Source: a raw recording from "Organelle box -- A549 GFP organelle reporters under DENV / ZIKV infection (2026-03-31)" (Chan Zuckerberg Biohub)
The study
Live human A549 lung adenocarcinoma cells, each well carrying one GFP-tagged organelle marker, were imaged in 3D on a spinning-disk confocal in Dengue-infected, Zika-infected and two uninfected wells. The collection allows organelles and cell shape to be compared across these conditions. With this marker there are 17 uninfected fields (wells A2, B2), 9 Dengue (C2) and 9 Zika (D2).

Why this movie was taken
It is one uninfected control field, from well B2. Left panel: GFP-TOMM20, marking the mitochondrial outer membrane, as a maximum projection that may not span the whole cell depth. Right panel: label-free phase of the same field, one plane. There are only 4 frames, at 0, 6, 12 and 18 h after the first; cells can move, divide or detach unseen between them. Scale 0.352 µm per pixel. Fluorescence is reduced in size, with fixed contrast and gamma 0.7; the brightest parts can saturate. Bleaching, drift and focus were not corrected. No channel reports infection, and the virtual-stain channels are not shown. Fields of one well may overlap and are not independent replicates. The field was not chosen for what it shows.

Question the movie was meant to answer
Without virus, what do the mitochondrial signal, cell shape and cell coverage look like over 18 h, and does anything change, as a baseline for the infected wells?

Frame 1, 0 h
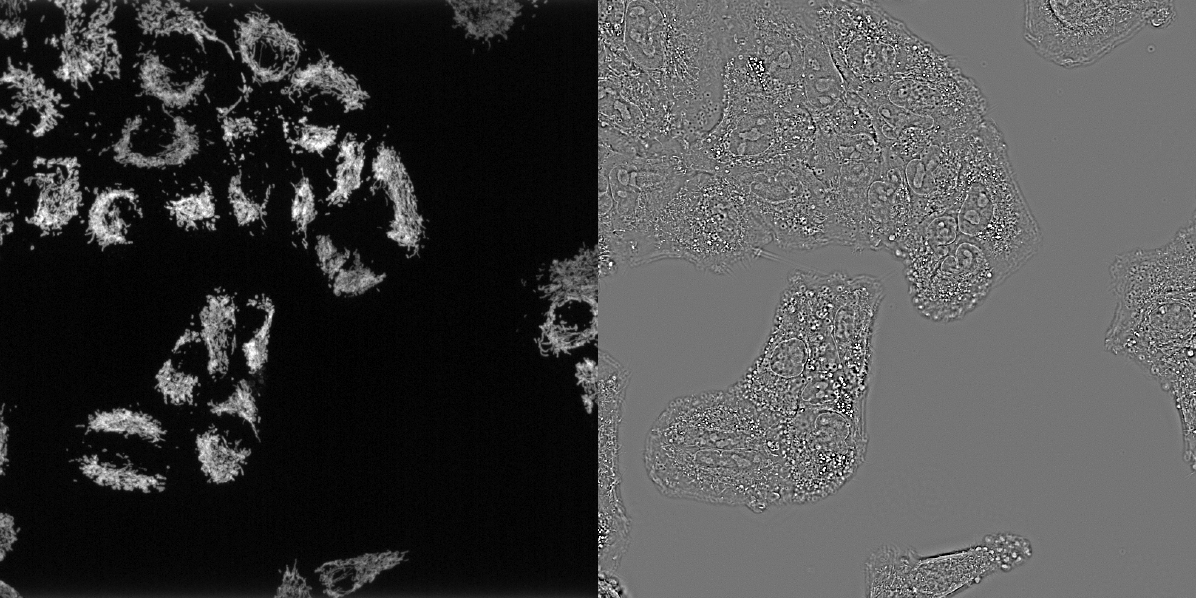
These A549 cells are epithelial-like and grow as cohesive islands. Each has a mitochondrial network that makes ATP and is constantly reshaped by fusion, fission and transport along microtubules. TOMM20 is a receptor of the outer-membrane import complex, so GFP-TOMM20 outlines the organelles and reports their shape and position, not their membrane potential or respiration. Flaviviruses are known from other work to alter mitochondrial form and signalling, and this uninfected well shows how much the cells change without virus.

At the start the cells are well spread and attached. A large sheet and a smaller island, with a few cells at the edges, leave about half the substrate bare, so there is room to migrate and proliferate. Mitochondria gather around the nuclei as crescents, rings or compact patches of short tubules, with a few loose fragments farther out. Phase shows cytoplasm continuing well beyond them, so the dark gaps between clusters are mostly mitochondria-poor cell margins and nuclei. In the small island, two mitochondrial bands flank what look like paired elongated nuclei, perhaps a binucleate cell or recent daughters. Refractile granules, probably vesicles or lipid droplets, are common, and rounded protrusions crowd a few free edges, so even uninfected cells show some surface blebbing.

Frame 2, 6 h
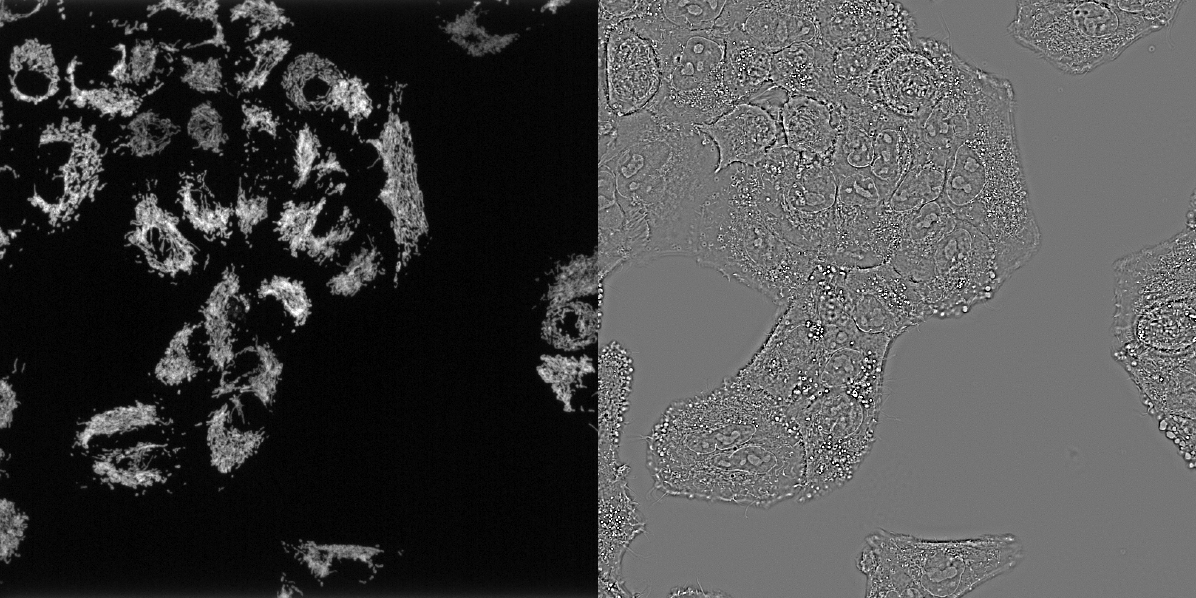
The sheet and the smaller island have joined, probably because migrating edge cells met and began to adhere, as epithelial cells do. Phase now shows continuous cytoplasm across part of the former gap, perinuclear mitochondria occupy the junction, and cell cover has risen from about 53% to 59% of the field. Mitochondria still surround nuclei as rings and crescents of short tubules, some longer and looser, so each network appears remodelled to fit its cell's new shape. At the sheet's outer edge, a network already lying along the free border has lengthened from about 40 to 60 µm, probably following the cell's elongation and its microtubules.

Some cells may be passing through the cell cycle. Within the sheet, two neighbouring compact cells with sharp phase outlines carry networks about one-third dimmer than the typical one. They may be daughters respreading after an unseen division, though lower expression or a different height would also fit. A few other cells have rounded up, with crisp outlines and mitochondria closed around a dark nuclear space; they may be approaching mitosis, but no chromosomes or spindle are visible. Between the twin bands both nuclei are now clear, with no obvious border between them. The lower set of mitochondria curls around its own nucleus, so a binucleate cell and two tightly apposed cells both remain possible. The blebbed tip of the cell near the bottom has smoothed while the cell stays spread, so those protrusions were reversible; small blebs now bead several other free margins.

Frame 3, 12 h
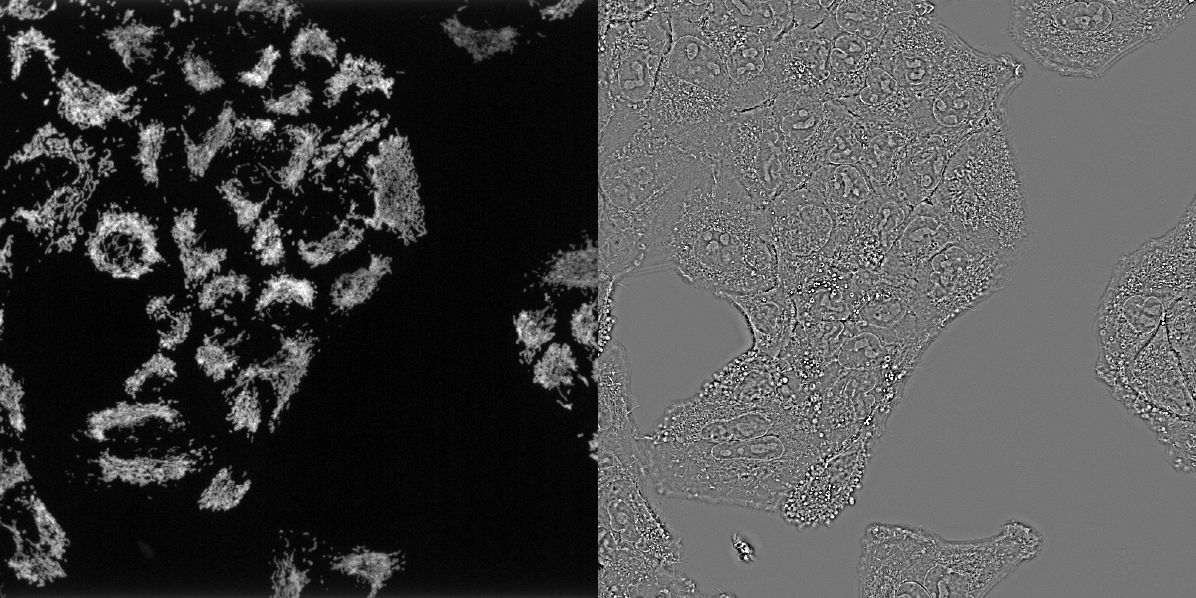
The A549 cells keep consolidating into one epithelium, now covering about 66% of the field. The narrowest part of the bridge between sheet and former island has widened from roughly 53 to 71 µm, with several perinuclear mitochondrial clusters inside it and a smoother outer border, suggesting that cells moved in and strengthened adhesion rather than only touching. Division may have contributed but was not seen.

The two compact, dim cells no longer stand out, so whatever set them apart was temporary; this fits respreading daughters, though they cannot be traced individually. In the island near the opposite field edge, smaller networks sit in wedge-shaped cells with crisp borders close to where a rounded cell stood at 6 h. They are possibly its daughters, or cells that moved into view. The stretched network at the sheet's edge has shortened to under 40 µm and widened, again probably following its cell's shape. Between the twin mitochondrial bands, two elongated nuclei lie nearly in contact, too close to tell whether a membrane separates them.

At the tip of the former island one cell is contracted, granular and heavily blebbed, yet its mitochondria remain bright. A refractile body with only faint TOMM20 signal lies on the bare substrate nearby, perhaps a dead cell or shed fragment. Elsewhere cells stay spread and tubular networks persist, with no general fragmentation or loss of signal.

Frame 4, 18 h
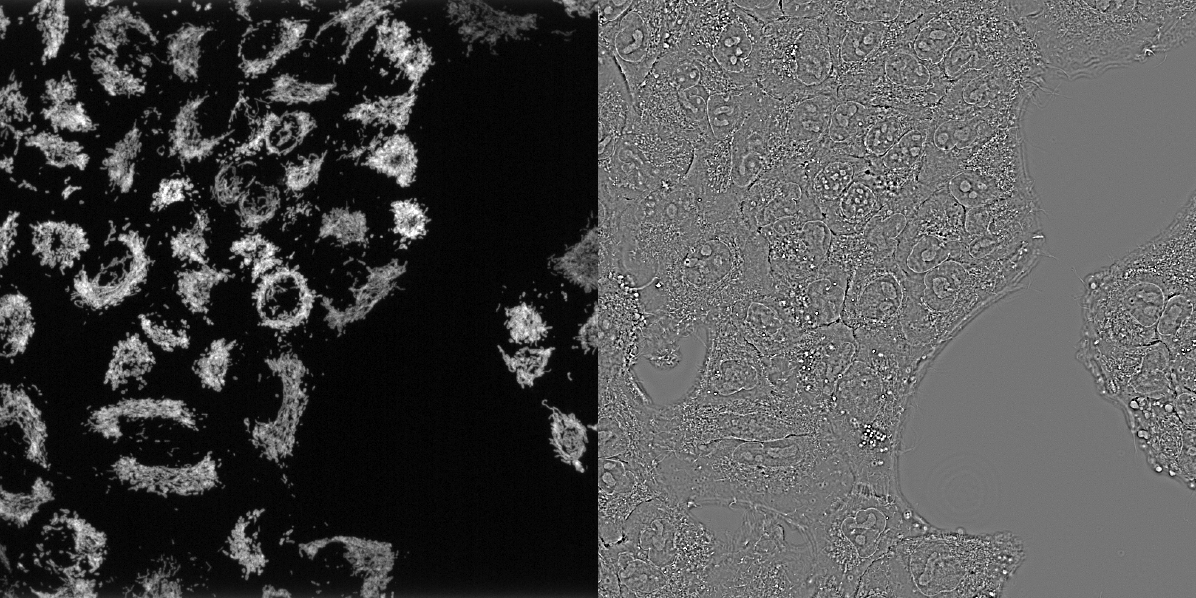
The A549 sheet is closing its bare spaces, with cover rising to about 77%, the largest gain of any interval. It has merged with cells on its lower side and with the island above, and its lateral notch has shrunk from about 1,400 µm² to a few hundred; another small gap remains near the lower junction. The new free border is a smooth concave arc. Other epithelia favour actomyosin purse-string movement at concave edges and crawling at convex ones (PMC12527913), so tension may shape this arc, though myosin is not reported here. Migration and spreading likely drive closure, with division possibly helping. The island opposite stays separate, with rounded blebs along one margin.

A sharp line in phase now runs between the nuclei of the twin-banded region, reaching beyond the lower nucleus at both ends, as cell borders do elsewhere in the sheet. This favours two neighbouring cells, perhaps sisters, each holding its mitochondria on the side away from the other, over one binucleate cell. The upper nucleus is less distinct in this plane.

Mid-sheet, two adjacent small, round nuclei are wrapped in dim, basket-like TOMM20 networks, and each contains many small bodies. Human nuclei start with about ten nucleoli after mitosis, which later fuse into fewer, larger ones (PMC6879204), so these are probably recent daughters, although mitosis was again unseen. At the outer edge, compact clusters replace the broad network, whose cell probably retracted, moved or divided. Some cells hold shorter, rounder mitochondria and others long tubules, so this mixture, without general fragmentation or signal loss, is the uninfected baseline.

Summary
A549 cells grow as an epithelium in which each cell's mitochondria form a remodelling network around the nucleus, leaving the cell margins mitochondria-poor. GFP-TOMM20 shows where these organelles lie and their shape, not their respiration. At 0 h, separate islands covered about 53% of the field. By 6 h (59%) the main sheet had met the smaller island, and by 12 h (66%) the bridge had widened and held several perinuclear networks. By 18 h (77%) the sheet had merged with cells above and below, leaving one island separate. Migration and spreading probably drove this. Nuclei counted by eye rose from roughly 28 to 50, more than cover did, which fits proliferation, but cells also entered and no mitosis was caught. Networks changed with their cells: one at the outer edge lengthened along the border by 6 h and was shorter and broader at 12 h, and compact clusters occupied that region at 18 h. Blebs came and went on some margins, while most cells stayed spread.

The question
The movie answers this partly. Without virus, mitochondria remain perinuclear crescents, rings, patches and bands in all four frames, mixing tubules with shorter pieces, without widespread fragmentation or collapse. Mean signal within the mitochondria stays within about 5% over 18 h, and they occupy a steady 30–32% of the cell-covered area. Cell cover rises in every interval, most between 12 and 18 h. Three other uninfected fields, one from this well and two from the other, gained a similar 18–25 percentage points, and one Dengue and one Zika field also filled in, so rising cover alone does not mark the uninfected state. Infected wells should be compared at matched time and density. Blebs and a refractile body on bare substrate at 12 h show that such features are not specific to infection. Six-hour gaps hide divisions and deaths, and one field cannot represent the well.

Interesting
First, two elongated nuclei lie side by side between two outward-facing mitochondrial bands throughout the movie. They could belong to one binucleate cell, but at 18 h a sharp border-like line runs between them, favouring two cells, perhaps sisters, that keep their mitochondria away from the shared side. Confidence is moderate; membrane and DNA labels in 3D would test it.

Second, adjacent compact cells with dim networks appear at 6 h, and two small round nuclei in dim mitochondrial baskets at 18 h, each nucleus with many small bodies. Human nuclei hold about ten nucleoli just after mitosis, which then fuse (PMC6879204), so the 18 h pair are probably new daughters. Confidence is fairly high at 18 h, lower at 6 h, when other cells had also rounded up. Imaging every few minutes with a histone marker and full-depth stacks would decide.

Third, the merged sheet forms a smooth concave border at 18 h. A contractile actomyosin cable could shape it, as concave edges favour in other epithelia (PMC12527913), or cells could crawl forward by lamellipodia. Confidence in the mechanism is low; F-actin and myosin imaging, laser cutting of the edge and myosin inhibition would separate these.

